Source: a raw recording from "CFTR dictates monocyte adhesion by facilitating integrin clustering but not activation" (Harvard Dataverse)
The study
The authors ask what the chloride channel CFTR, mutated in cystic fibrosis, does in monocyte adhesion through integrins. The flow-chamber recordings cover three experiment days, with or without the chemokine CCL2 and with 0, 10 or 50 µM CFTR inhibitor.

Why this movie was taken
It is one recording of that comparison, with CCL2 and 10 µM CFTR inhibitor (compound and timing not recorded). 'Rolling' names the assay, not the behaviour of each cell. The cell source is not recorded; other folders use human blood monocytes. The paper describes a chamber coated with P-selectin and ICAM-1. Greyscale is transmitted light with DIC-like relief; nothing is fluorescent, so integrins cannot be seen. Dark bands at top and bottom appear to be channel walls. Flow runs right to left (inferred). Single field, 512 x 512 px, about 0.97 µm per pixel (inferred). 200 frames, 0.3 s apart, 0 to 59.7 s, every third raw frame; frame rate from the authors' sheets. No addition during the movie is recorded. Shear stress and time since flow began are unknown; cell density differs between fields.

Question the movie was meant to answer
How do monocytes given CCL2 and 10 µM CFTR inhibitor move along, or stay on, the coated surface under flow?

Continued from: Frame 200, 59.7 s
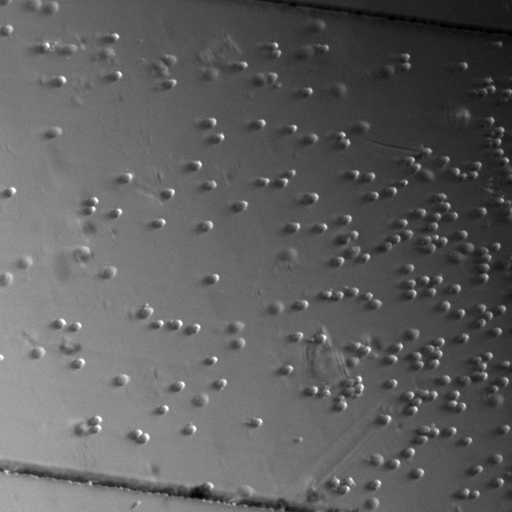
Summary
Monocytes under flow bind an artificial vessel wall with bonds of unequal strength. P-selectin–PSGL-1 bonds probably support rolling, and chemokine-activated integrins gripping ICAM-1 could support arrest; neither is visible.

From 0 s, several isolated monocytes held throughout while others travelled downstream, typically at 1–3 µm/s, with pauses and slips. Some appear to have converted: rolling cells reached their final spots at about 22 and 28 s and held to 59.7 s, part of a group that landed near the lower wall rolled and then stayed from about 36 s, and the lower string's rear pair held from about 40 s. Slow creeping was not commitment, because some creeping cells vanished (16.8, 22.5, 42.0 s).

New monocytes often appeared just downstream of attached cells (from 11.1 s), fitting secondary capture, which human monocytes make through L-selectin–PSGL-1 (PMC6527602), though some were cells that had slid or been caught again. From 37.5 s, preformed clumps landed, stretched and fragmented. One was swept off at 54.0–54.3 s after pulling against two cells held since 0 s, which did not shift; another dispersed among attached neighbours. By the end the upstream quarter held about twice as many cells, with rolling, release and stable hold still coexisting.

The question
The movie answers it partly. Under CCL2 and 10 µM inhibitor, many monocytes roll slowly and irregularly, a minority hold firmly, and some detach. Comparing 0.0, 22.5, 39.3, 49.5 and 59.7 s shows the fixed and displaced cells; 21.9–22.5 s and 54.0–54.3 s show losses. The 10 µM dose therefore does not abolish stable attachment.

Other recordings of the same day give a scale. Among tracked objects, about 37–47% hold still over 6 s here and 42–64% in a second field of this condition, against 76–87% in two fields with CCL2 alone and 0–7% in two fields without either. Firm hold thus goes with CCL2, which argues against simple nonspecific sticking, and is less frequent with the inhibitor. That is suggestive, not proof: there are only two fields per condition, crowding differs greatly, and exposure time, shear, time since flow began and inhibitor effectiveness are unknown. Integrin use is still inferred, integrin activation and integrin clustering are separately regulated routes to adhesion (PMC13685610) that this movie cannot tell apart, and cells attached before 0 s have unknown histories. Matched, replicated recordings, including 50 µM and inhibitor without CCL2, are needed.

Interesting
1. Clumps of about eight monocytes arrive after 37 s and break where some cells grip the wall. They could reflect homotypic adhesion, attached platelets or handling; one shed group contains beads smaller than monocytes. I am confident of the clumps, not their cause. Staining for platelets (CD41), imaging cells before perfusion, and blocking β2 integrins or L-selectin would help separate these.

2. Attached monocytes seem to seed recruitment downstream, yet some "recruits" are recaptured or redistributed cells; one slide of about 45 µm to a new neighbour (56.4–57.6 s) can be followed directly. Counting appearances could therefore overestimate capture from flow. I am moderately confident. Full-frame-rate tracking, sparse two-colour labelling, and L-selectin or PSGL-1 blockade would separate the routes.

3. Some held monocytes lose relief in place: five of ten sharp cells that held for the whole minute lost more than 15% of it, and one near the upper wall lost almost half, mostly after 35 s. Cells already soft mostly kept theirs, which argues against a general focus drift, and the same fading occurs with CCL2 alone. This could be early flattening after arrest, which would fit the soft look of other fixed cells, but local focus remains possible. My confidence is moderate. Interference reflection imaging of the contact area, with ICAM-1-free controls, would test it.

